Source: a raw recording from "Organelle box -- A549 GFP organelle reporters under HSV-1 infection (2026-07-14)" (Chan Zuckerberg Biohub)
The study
Live human lung adenocarcinoma A549 cells, each well carrying one GFP-tagged organelle marker, are left uninfected or given mCherry-tagged herpes simplex virus 1 (HSV-1) at MOI 3 and imaged by spinning-disk confocal every 3 h.

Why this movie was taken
It is one of 32 infected fields (wells C5, D5) filmed with this marker, alongside 18 uninfected fields (A5, B5); it was not chosen for what it shows. Four panels show one field. Top left: GFP-PNPLA2, a lipid droplet marker, as a maximum projection that may not span the full cell depth. Top right: label-free phase, one plane, reconstructed from brightfield. Bottom left: the virus's mCherry, a reporter that fills infected cells, one plane. Bottom right: Hoechst (DNA), one plane. There are 6 frames, at 0, 3, 6, 9, 12 and 15 h after virus addition; 0.351 µm per pixel. Fluorescence is shown with gamma 0.7 and fixed contrast; the brightest parts can saturate. There is no correction for bleaching, drift or focus. Cells can move, divide or detach unseen between frames.

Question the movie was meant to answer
Over 15 h after HSV-1 is added, do the PNPLA2 signal, cell shape, nuclei and viral mCherry change, and if so when and in which cells?

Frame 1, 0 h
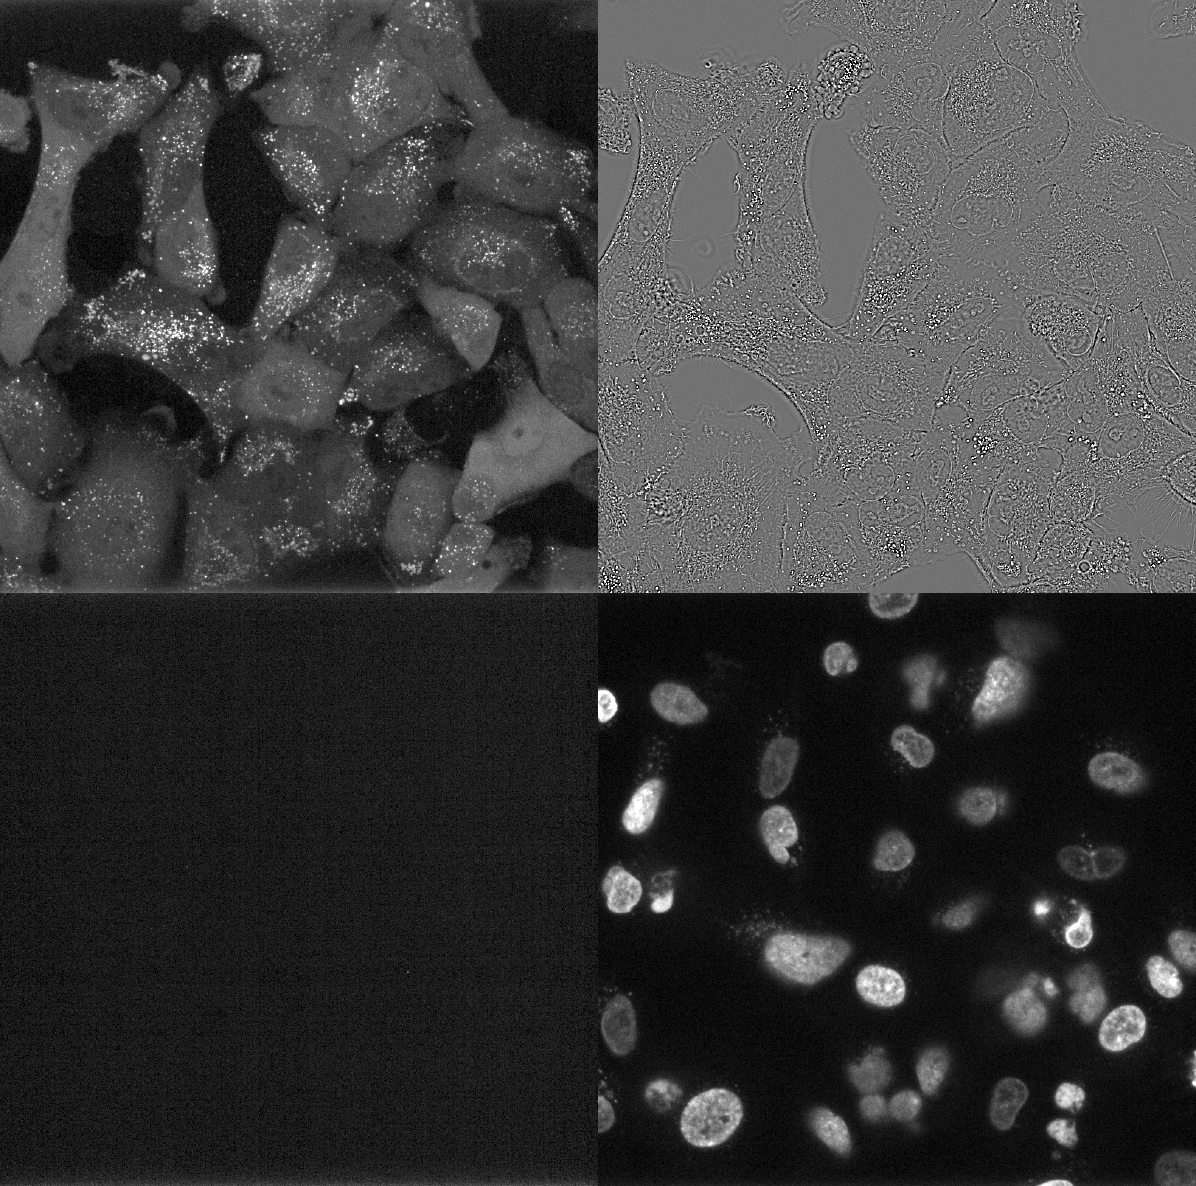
These A549 cells are still running their ordinary lipid economy, with no sign yet of viral gene expression. PNPLA2 (ATGL) is the lipase that takes the first step in breaking down stored triglyceride. It works on the droplet surface, and the fatty acids it frees can feed mitochondria, membranes or signalling. Here the tagged enzyme sits on many small puncta, often gathered beside the nucleus, over a diffuse pool in the cell body. The balance varies: some cells are packed with bright puncta, while a few have strong diffuse signal and few puncta, probably reflecting differences in tag expression and lipid load.

HSV-1 is known to deliver its genome to the nucleus, where it transcribes, replicates and packages DNA, displacing host chromatin and reshaping the cell. At MOI 3 most cells should receive virus, though unevenly. The experiment asks whether droplets, shape and nuclei change as the reporter appears.

The mCherry panel is blank, as expected before the reporter has been made. Most cells are spread and in contact, with textured oval nuclei. A rounded, granular cell and several small, very bright or fragmented nuclei show that some cells were already stressed or dying, so such nuclei cannot later be credited to the virus automatically.

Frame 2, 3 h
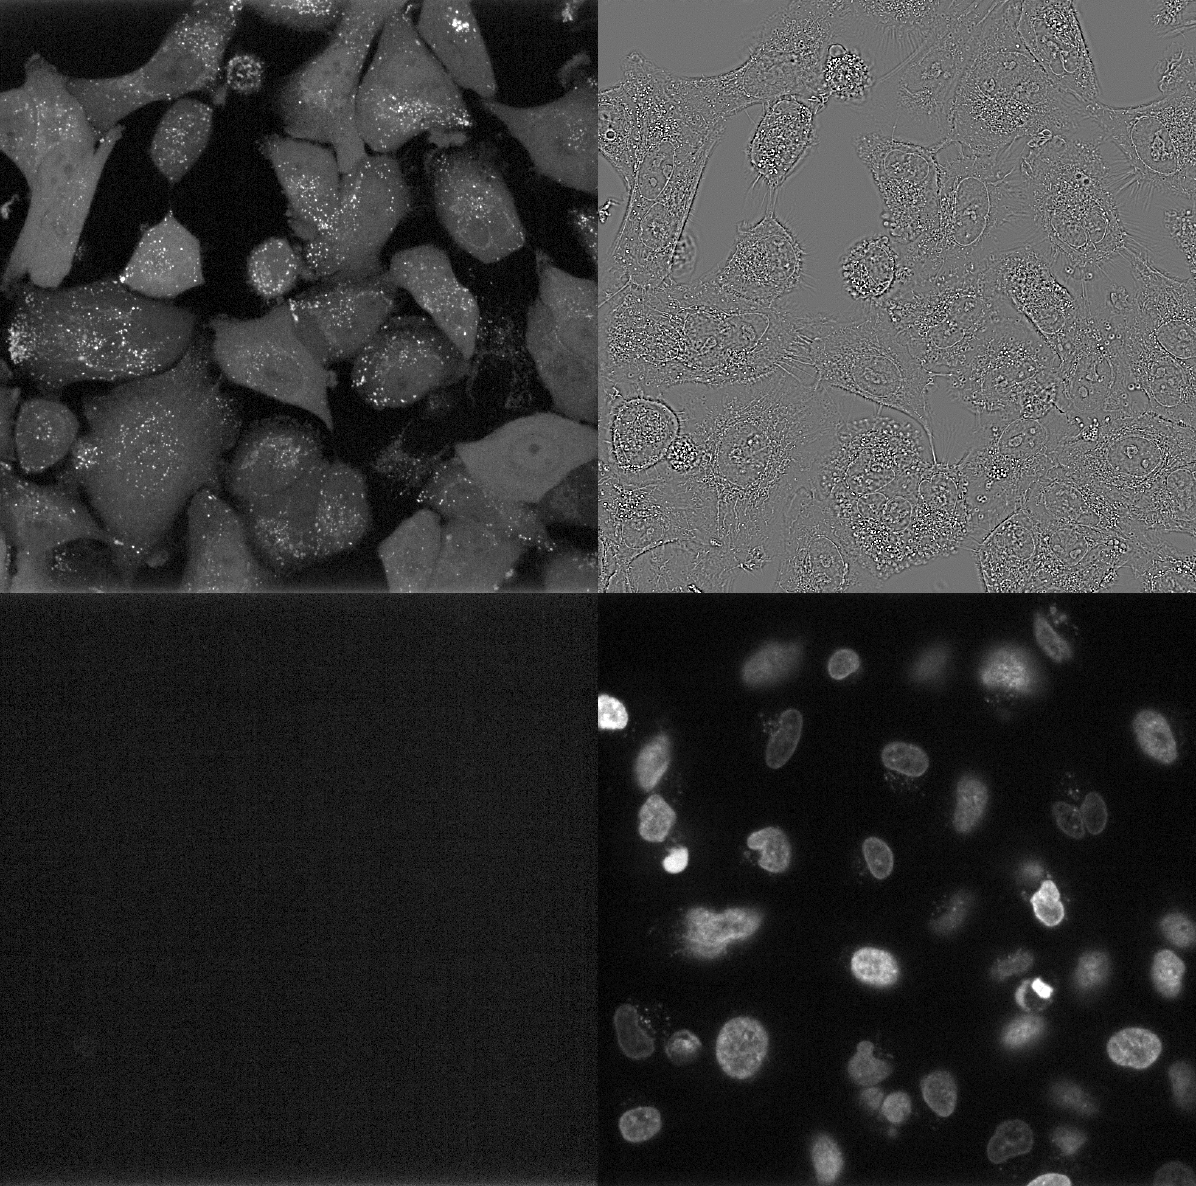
Any infection under way is still upstream of detectable reporter, yet the cells have begun to pull in. mCherry remains blank apart from a barely visible haze over a small, granular dying cell, which could be autofluorescence. Elsewhere, HSV-1 immediate-early and early genes are typically active by 3 h, so silence here does not show that cells are uninfected.

Two neighbours that lay along one another have drawn apart into compact bodies joined by a thin strand, another cell has rounded, and the group near the bottom has contracted into a tight island. Cell-covered area falls by about a tenth, whereas uninfected fields of the same experiment spread by 13 to 21% over these 3 h. Weakened adhesion or higher contractility is therefore probably linked to virus addition rather than to ordinary motility or imaging, although well differences remain possible.

PNPLA2 puncta look sparser in several cells, including the heavily loaded one, against a more even diffuse pool. Uninfected cells lose about a fifth of their puncta per unit area in the same interval, so this thinning needs no virus; settling after handling, lipolysis, enzyme release or bleaching could contribute. Some nuclei look smoother and more rim-stained, but a few already did, so viral chromatin remodelling is not established.

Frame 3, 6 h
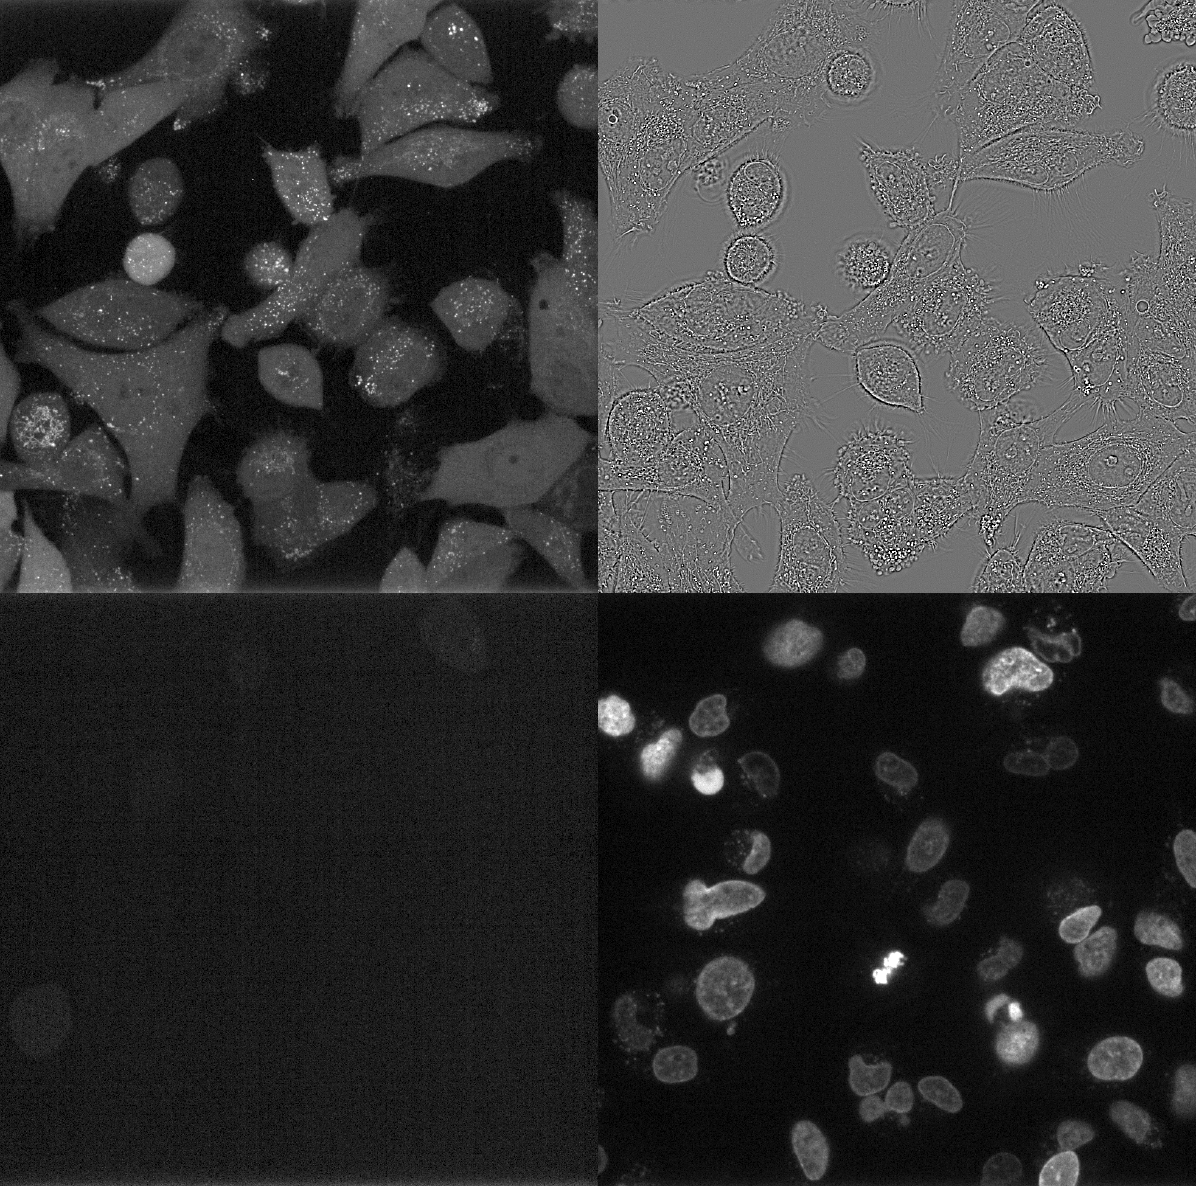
Viral gene expression has now become detectable, but only in a few cells. mCherry is just above background in the crowded cell near the top with bright PNPLA2 puncta and in a rounded cell at the left edge, and is fainter still in two other rounded cells. Differences in virus dose or entry time probably explain the spread; dark cells may still be infected.

The two clearest reporter cells have dim, rim-stained nuclei, one now deeply folded. Both nuclei already looked rim-stained at 3 h, so viral chromatin displacement is plausible, although similar nuclei elsewhere lack mCherry.

Contraction has continued: the two cells joined by a strand are now rounder, one almost a sphere with smooth PNPLA2 signal, and gaps have widened. In contrast, the left-edge reporter cell has gained large, crowded puncta, so droplet loss is not a uniform response. One lens-shaped cell has very bright, condensed chromatin, probably mitotic, though death is possible.

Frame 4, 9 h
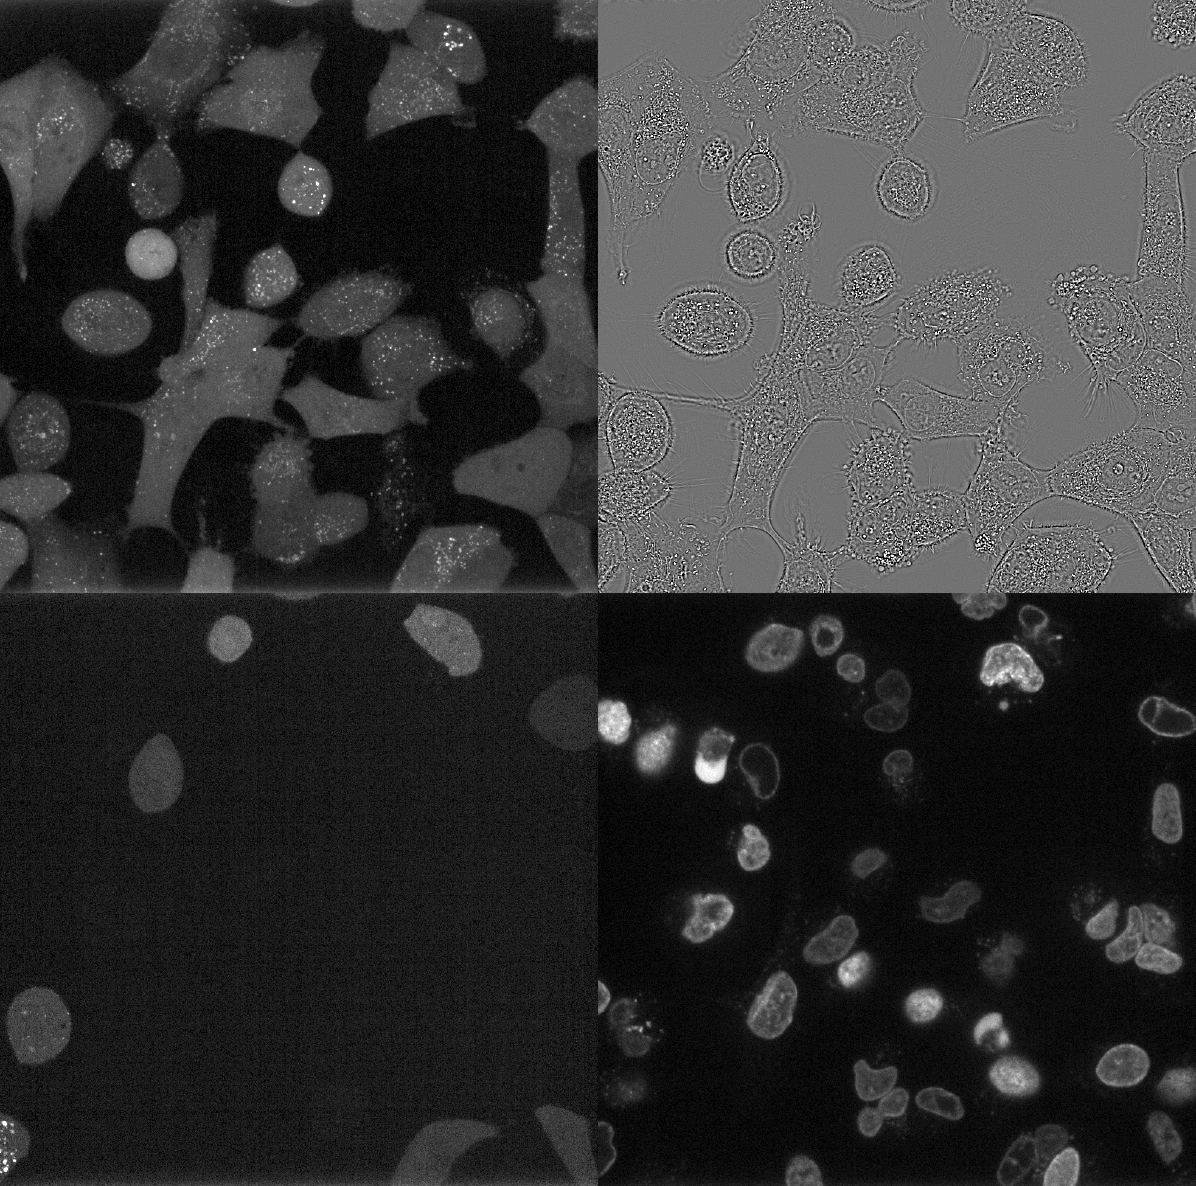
Viral expression is now climbing and recruiting more cells. mCherry has brightened in the four cells that were faint at 6 h, and signal has appeared in others at the upper right, bottom right and lower left. The lower-left cell also has bright grains, possibly reporter aggregates or autofluorescence.

Several reporter cells now have hollow nuclei with Hoechst confined to the rim. The upper-right cell is telling: its nucleus was textured at 6 h and became rim-stained as mCherry emerged. This strengthens the case for expanding viral replication compartments pushing host chromatin outward, though the compartments themselves are unlabelled.

PNPLA2 does not follow one course. The left-edge reporter cell has lost much of its crowded puncta, while the crowded top cell keeps bright ones. A reporter-dark cell has rounded with fewer, larger puncta, perhaps from droplet fusion, so rounding need not await detectable mCherry.

The condensed chromatin seen at 6 h was probably mitotic: two compact nuclei now lie nearby, in reporter-dark cells.

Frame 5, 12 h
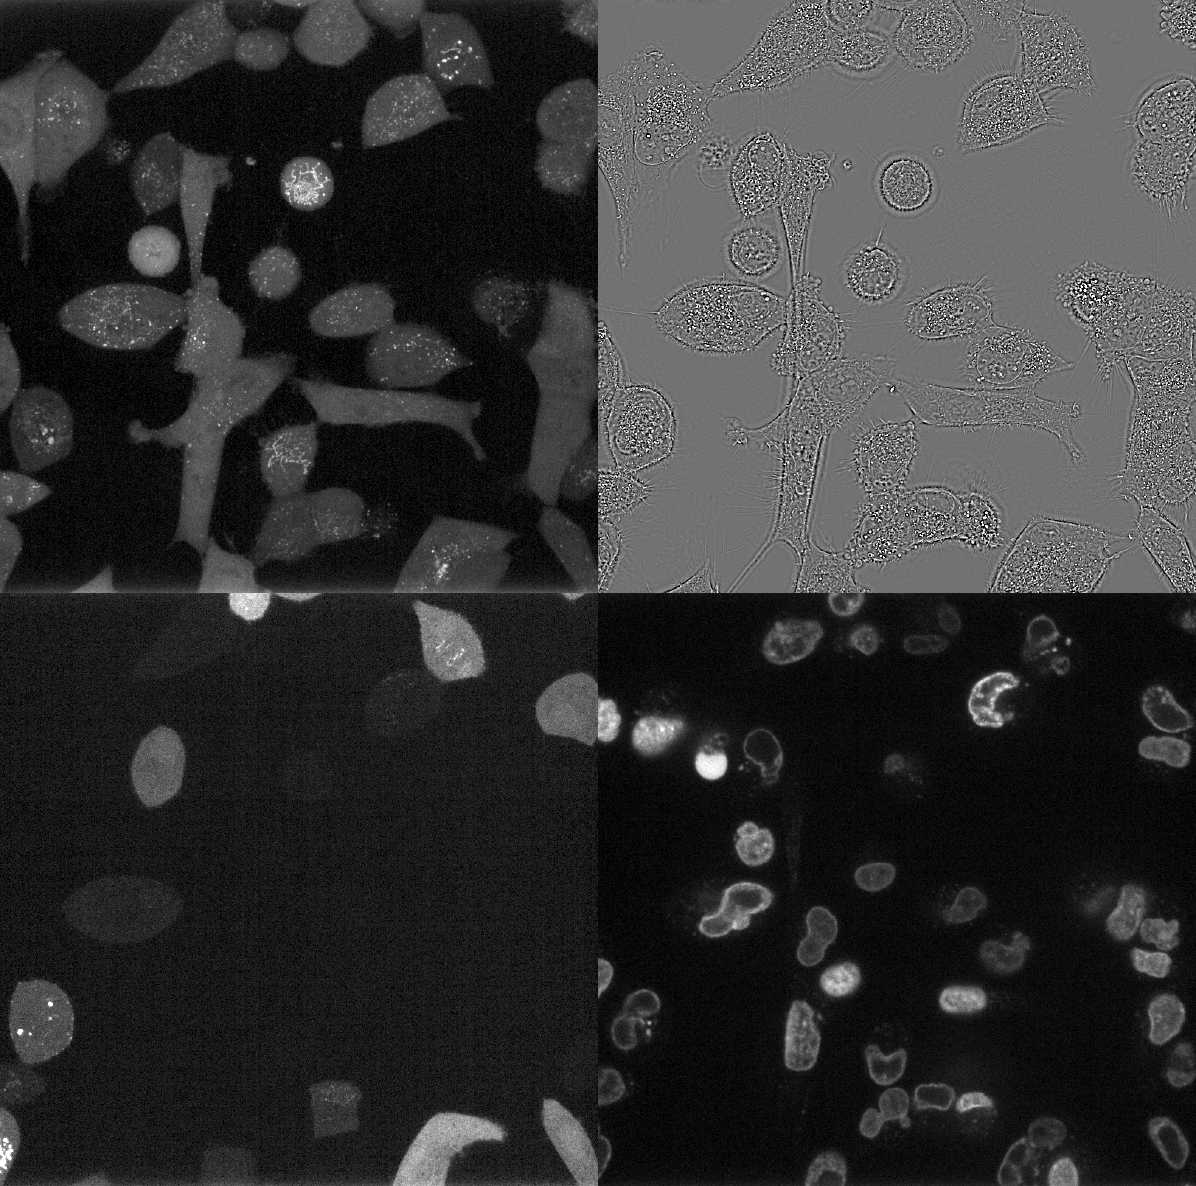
Viral expression is now spreading through the population, though cells remain far out of step. The two lower-right reporter cells and the upper-right ones have brightened strongly, while faint mCherry has appeared in several previously dark cells, so the reporter lags virus addition by different times in different cells. In other work, mCherry onset varied by more than 3 h between cells even at MOI 5 (PMC5671993).

The lens-shaped cell on the left shows the order best. Its nucleus was already clearing locally at 9 h while the cell had at most a trace of reporter; now the nucleus is hollow with a bright rim, and mCherry is clear but dim. Another newly faint cell has drawn its chromatin into a clumpy crescent. Both fit replication compartments displacing host DNA.

PNPLA2 has gathered into bright chains or clusters in several cells, including one fully rounded cell that has lost its strand. Droplets may be clustering or fusing, but this occurs across the range of reporter levels: mCherry is undetectable in one chain-filled cell, barely visible in the rounded one and strong in the top-right cell. mCherry also forms short streaks in that top-right cell; GFP bleed-through is unlikely, because brighter PNPLA2 puncta at 0 h gave no mCherry signal, leaving aggregated reporter or autofluorescence. Meanwhile, some reporter-dark cells remain elongated, with textured nuclei.

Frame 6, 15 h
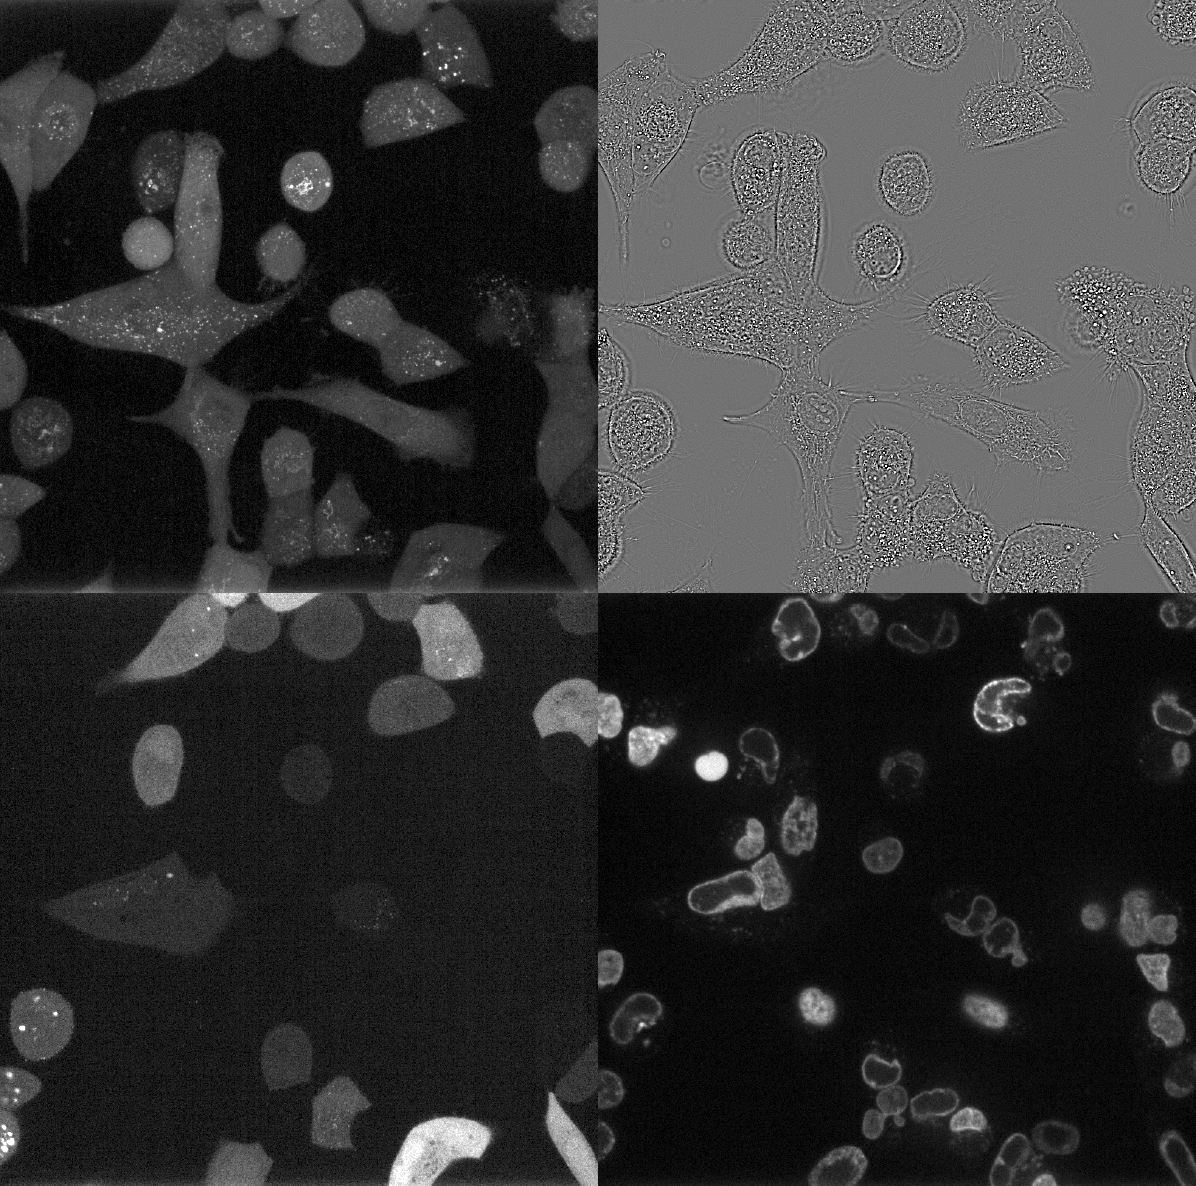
Reporter-positive cells now make up just over half of the cell-covered area, and roughly 40% of nuclei have hollow centres. The elongated cell at the upper left went from weak mCherry to strong signal in 3 h as its textured nucleus hollowed to a rim. Rounded top cells and the once chain-filled cell near the bottom have also become reporter-positive, so expression rises quickly after a variable delay.

PNPLA2's chains were not a stable end state. In that bottom cell they have broken into small, dim puncta; in the rounded central cell, now visibly reporter-positive, they have collapsed into a few clumps; and the top-right cell's short chain has given way to separate bright puncta. Reversible clustering would fit, but with no neutral-lipid dye, droplet fusion, lipolysis, enzyme release or a change of focus cannot be told apart.

The lens-shaped cell now appears continuous with its neighbour: dim mCherry spans a hollow and a textured nucleus. Cell fusion is plausible, because both the reporter and the diffuse PNPLA2 pool are nearly even around the two nuclei, without the extra brightness expected where two cells overlap; overlap still cannot be excluded. Several reporter-dark cells keep textured nuclei and are still elongating or moving, and I see no widespread lysis by 15 h: about as many nuclei remain as at 0 h.

